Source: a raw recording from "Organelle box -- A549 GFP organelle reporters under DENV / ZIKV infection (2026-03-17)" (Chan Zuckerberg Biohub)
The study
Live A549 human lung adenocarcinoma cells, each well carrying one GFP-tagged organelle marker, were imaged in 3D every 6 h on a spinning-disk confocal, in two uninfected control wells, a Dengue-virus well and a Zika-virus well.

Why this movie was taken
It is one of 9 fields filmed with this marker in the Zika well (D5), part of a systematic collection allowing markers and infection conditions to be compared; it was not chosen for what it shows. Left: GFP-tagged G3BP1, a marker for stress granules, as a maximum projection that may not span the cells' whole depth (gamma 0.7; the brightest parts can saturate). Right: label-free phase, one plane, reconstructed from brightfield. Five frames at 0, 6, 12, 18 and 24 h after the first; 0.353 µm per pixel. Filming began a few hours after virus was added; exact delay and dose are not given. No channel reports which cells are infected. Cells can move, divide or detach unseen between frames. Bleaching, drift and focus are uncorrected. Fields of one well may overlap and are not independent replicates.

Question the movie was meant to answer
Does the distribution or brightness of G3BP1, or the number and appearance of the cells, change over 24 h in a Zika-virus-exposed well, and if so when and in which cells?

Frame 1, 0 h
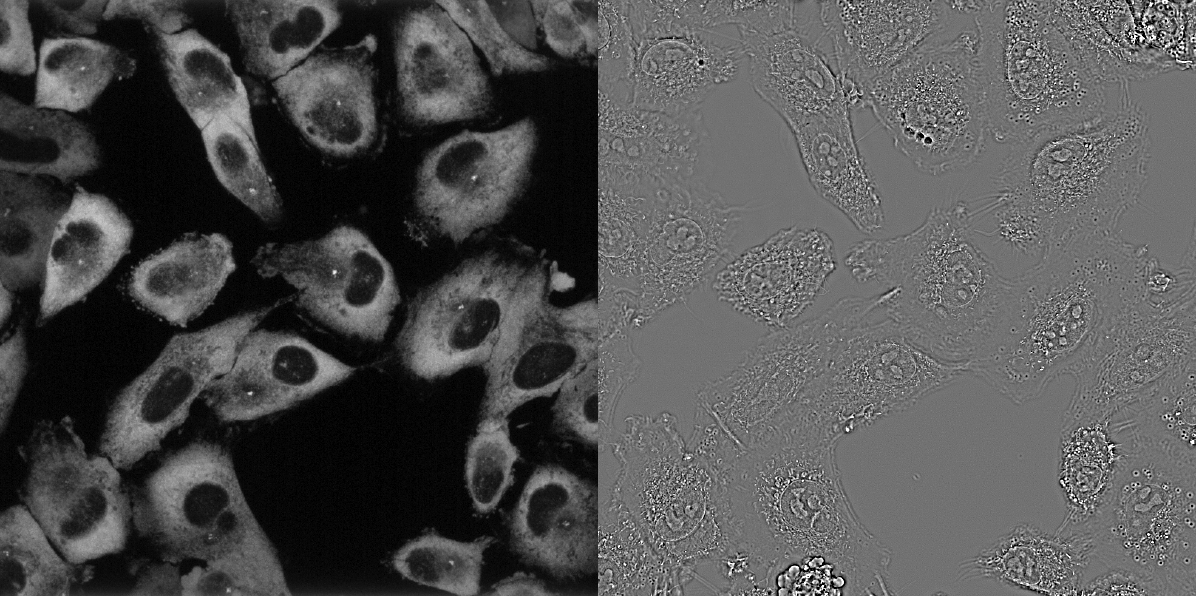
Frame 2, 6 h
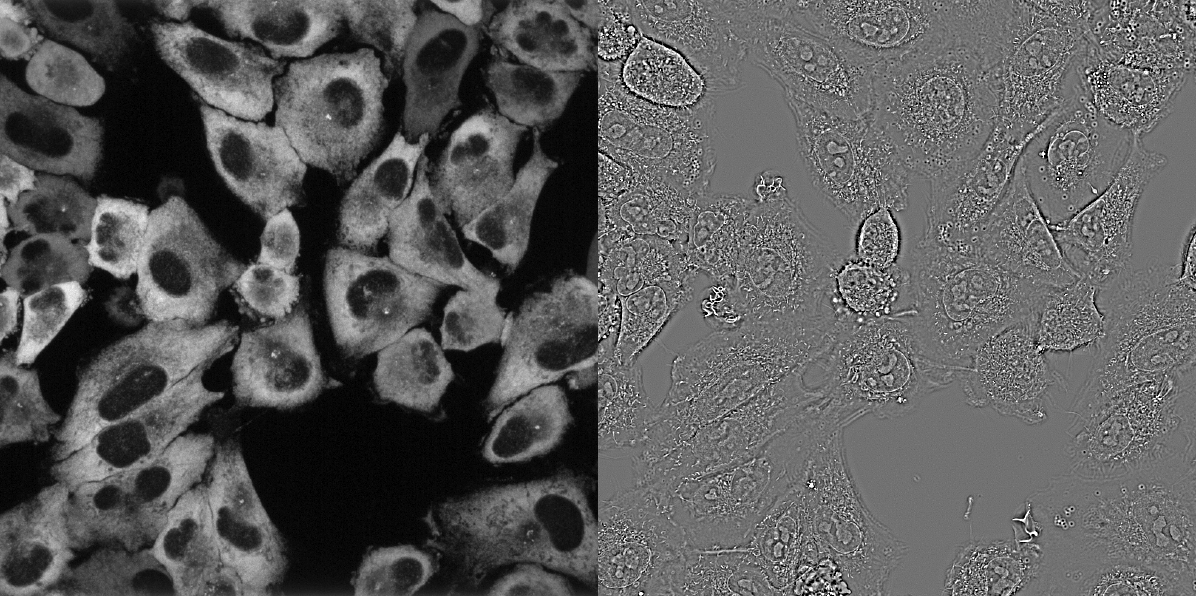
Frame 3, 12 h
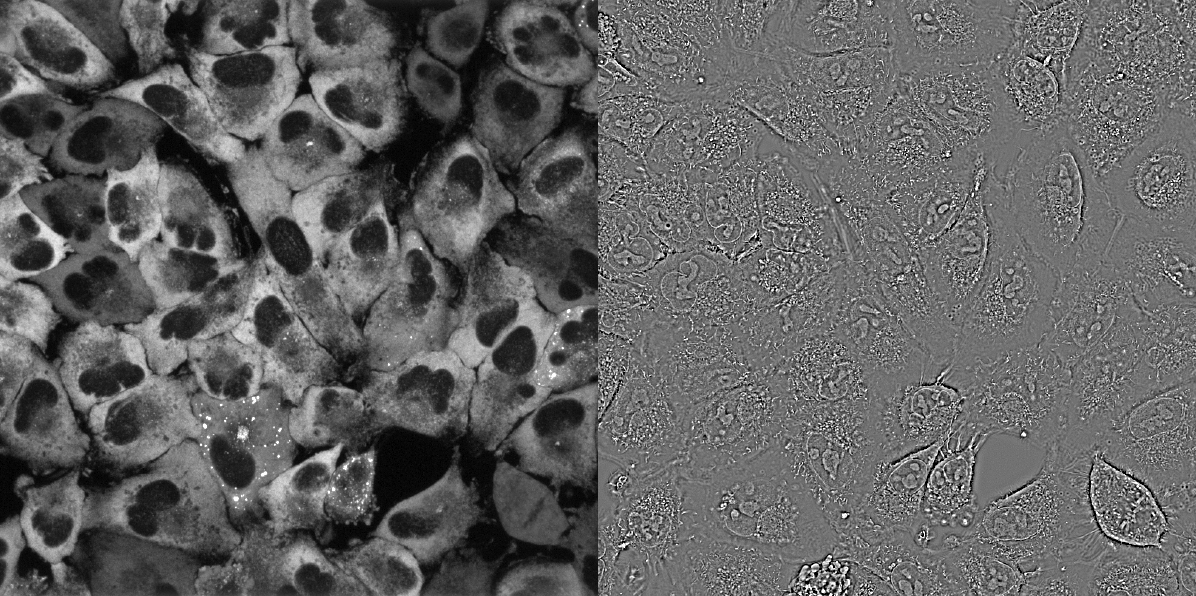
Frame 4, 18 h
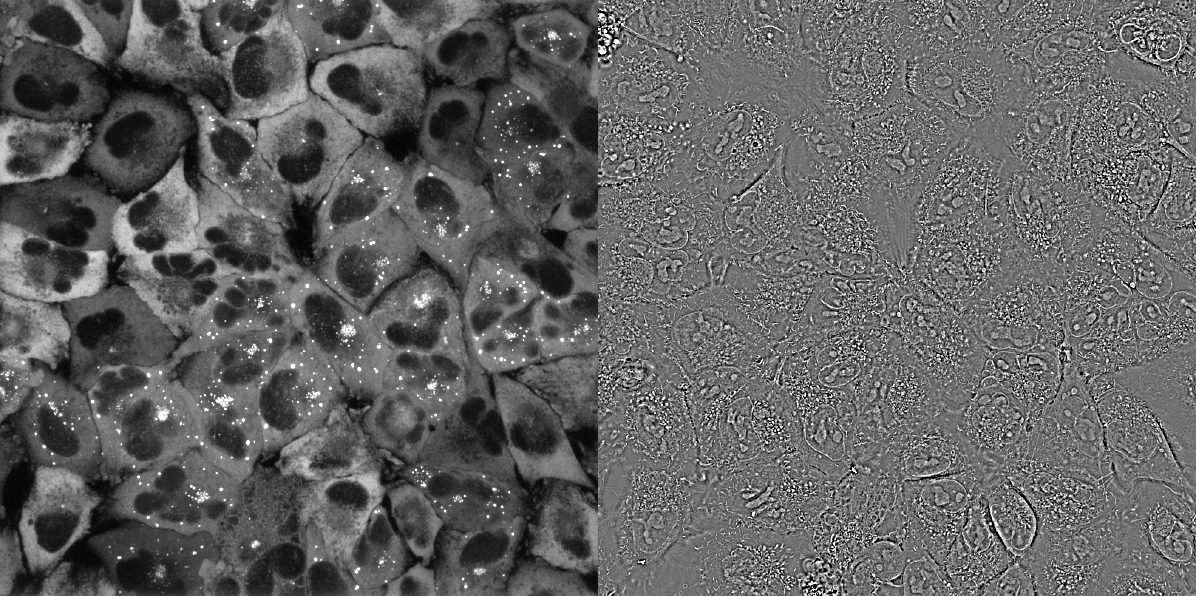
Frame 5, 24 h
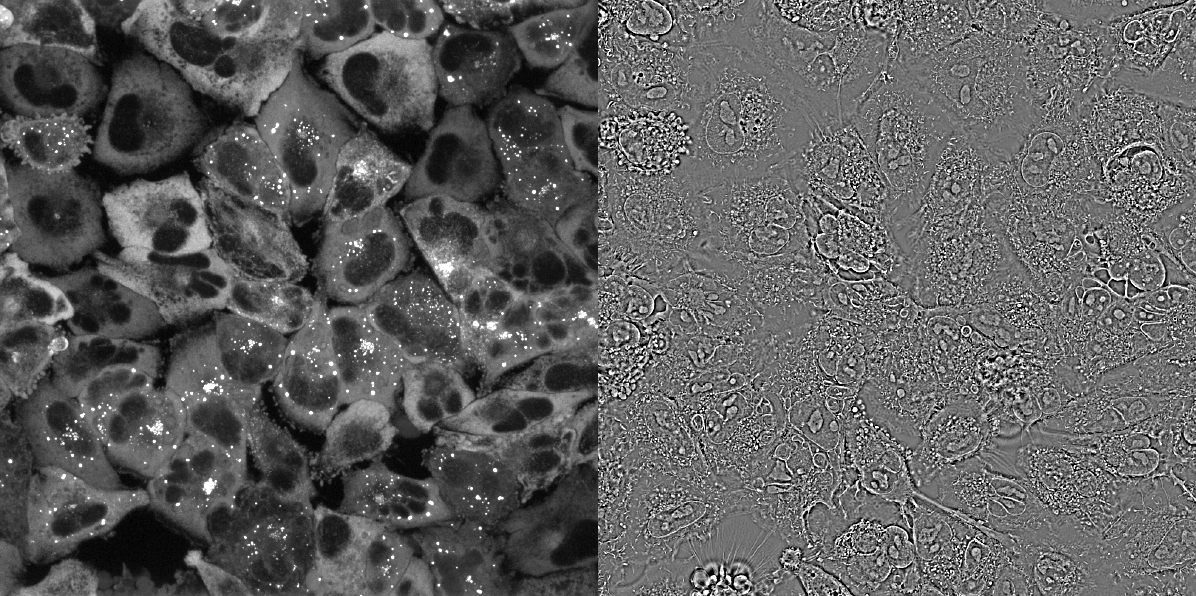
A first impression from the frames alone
Condensates occupy two places in the same cell: a single juxtanuclear cluster of fine bodies and larger round bodies toward the periphery. Seen: many responders have one tight cluster close to the nucleus, often beside its concave side, plus separate round bodies in the outer cytoplasm, with fewer in between. The first spread responder already shows both. Established: stress granules usually scatter and can fuse or move along microtubules; RNase L can generate small G3BP1 bodies distinct from stress granules. Inference: the cluster may mark a centrosomal site or the Zika replication zone, with G3BP1 recruited to viral RNA or membranes there, while outer bodies form on cellular RNA. The two sets could differ in composition and cause.

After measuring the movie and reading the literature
Infected-well cells gather stress-protein grains at one site
In a Zika-exposed well, some cells that form grains of the stress protein G3BP1 pack part of them into a tight patch in the central cytoplasm and scatter the rest; what the patch is, and whether its grains differ from the others, is untested.

Tests that would settle the reader's interpretation (viral, centrosome and granule-composition stains, drugs, the 3D stack) cannot be run on these movies, and two measurable parts of the description came out against it. Bodies inside and outside the patch had the same median area (0.37 µm², 11 patches, paired p = 0.68), though they span few pixels and many saturate. Patches were no closer to the nucleus than random cytoplasm (median percentile 0.47, nine cells).

What remains is a real spatial pattern. I marked eleven cells, one at 12 h and ten at 18 h, that hold a tight patch of G3BP1 bodies and separate bodies elsewhere. In nine outlined cells, density was 59 and 46 per 100 µm² in the inner rings, about 12 at 3-6 µm and 5-8 beyond. The largest cluster beat all 500 random placements in 6 of 9; in one of these it was a second, more peripheral cluster, so the central patch passed in 5 of 9. Three failed, perhaps because saturated bodies merge. The gap 'in between' is mainly a fall to a plateau. The cells were chosen for having a patch, so I claim nothing about how common it is.

The maximum projection could exaggerate the patch by stacking bodies where cells are thick; my random placements were two-dimensional. The fourfold fall across one ring seems steep for that, but this is inference.

By eye the pattern recurs in two further Zika fields of the same well and in some Dengue cells, so it is not specific to Zika, and is absent from two uninfected fields. Automated counts agree in direction but are impure, reaching 11 in an uninfected frame.

Uninfected and early frames often show a small bright spot or doublet beside the nucleus; detected compact spots lay nearer the nucleus than cytoplasm overall (2.4 against 5.6 µm). The patch may assemble there, possibly at the centrosome. Against this, no cell was followed from spot to patch, the dim-pocket test at baseline was negative, and late clusters lie further from the nucleus than early ones. I give it 40%.

The replication-zone reading stays open: Zika gathers membranes and dsRNA near the nucleus (PMC10754076), and G3BP1 meets envelope protein in Huh7 cells (PMC6613768). But in RNase L-knockout A549 cells, the nearest study, G3BP1 was not enriched at replication organelles and viral RNA was depleted from granules (PMC10830107). A stress-granule/RNase L-body split is less likely, since these are generally exclusive.

The record has no paper. Virus-linked G3BP1 granules are known; only the placement is new to my limited search.

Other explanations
1. Patch marks the perinuclear Zika replication compartment (about 25%). For: Zika gathers ER, NS proteins and dsRNA in perinuclear compartments; G3BP1 co-localises with E protein and is isolated with replication complexes in Huh7. Against: in RNase L-knockout A549, G3BP1 is not enriched in Zika replication organelles and viral RNA is depleted from granules; main compartments are 50-300 µm², against roughly 30 µm² here (3 µm radius). Test missing: viral stain.
2. Projection effect (about 15%): bodies from several depths stacked where the cell is thick. For: maximum projection; my random null was 2D and ignores thickness. Against: density falls about fourfold across one ring (46 to 12), which is steep for thickness alone (inference). Diffuse dimming there is no counter-argument, because a maximum projection does not scale with thickness. Test missing: the 3D stack.
3. Two kinds of condensate, RNase L-dependent bodies in the patch and stress granules outside (about 10%). For: both kinds occur in A549 lines. Against: generally mutually exclusive in a cell; no size difference measured. Test missing: PABPC1, emetine, knockouts.
4. Other causes, including general crowding of granules at the cell centre under any stress (about 8%). Test missing: arsenite on uninfected cells.
5. Display artefact (about 2%). Saturation merges bodies but cannot create patches; controls at the same contrast lack them.

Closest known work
Nearest that I opened: PMC10830107: Zika in A549 RNase L-knockout cells; 10% of infected cells have G3BP1 granules at 24 h, with p-eIF2α and PABPC1, depleted of viral RNA; G3BP1 not enriched at replication organelles. Same: virus, cell type, granules. Differs: knockout, fixed; no patch-plus-scatter in the passages read. Left as new: only that placement, in live cells.
PMC6613768 (opened by keywords): Huh7; G3BP1 co-localises with Zika E protein and is found with replication complexes. Differs: cell type; co-localisation, not a tight granule patch.
PMC10754076 (opened by keywords): perinuclear Zika main replication compartments, movement independent of microtubules; no match for G3BP1.
PMC7008361 (opened by keywords): small RNase L-dependent bodies in A549 after poly(I:C); no perinuclear or centrosome passage returned.
PMC11234502 (opened by keywords): review; such bodies form in several flavivirus infections and hold subgenomic viral RNA.
PMC9388085 (opened by keywords): PKR foci distinct from G3BP1 bodies.
Not opened, abstracts or citations only: PMC5066959 (rabies: stress granules closely connected to viral factories), PMC12282152 (arterivirus recruits G3BP1 to replication sites), PMC4056376 (TIA-1 at perinuclear tick-borne encephalitis virus sites, cited).

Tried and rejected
First granule detector merged patches into single objects and found almost no clusters; its companion script crashed. A more sensitive one resolved patches but called 2-25 clusters per frame in uninfected fields, with no clear Zika excess in the sparse field, so its field counts were discarded; with a higher cut-off uninfected frames gave 0-11, still including spots and bright edges. Baseline-spot test lost its printout in a check and its picture showed many false spots; the stricter repeat remained permissive. Size dichotomy, closeness to nucleus and baseline dim pocket: tested, not supported. Automated nuclei miss lobed nuclei and hand-cell masks include some dim corners, so nuclear distances are approximate. Outlines were drawn on patch-bearing cells and do not estimate frequency. In the previous draft I used diffuse dimming against the thickness rival and wrote 'most responders' without a count; both withdrawn.

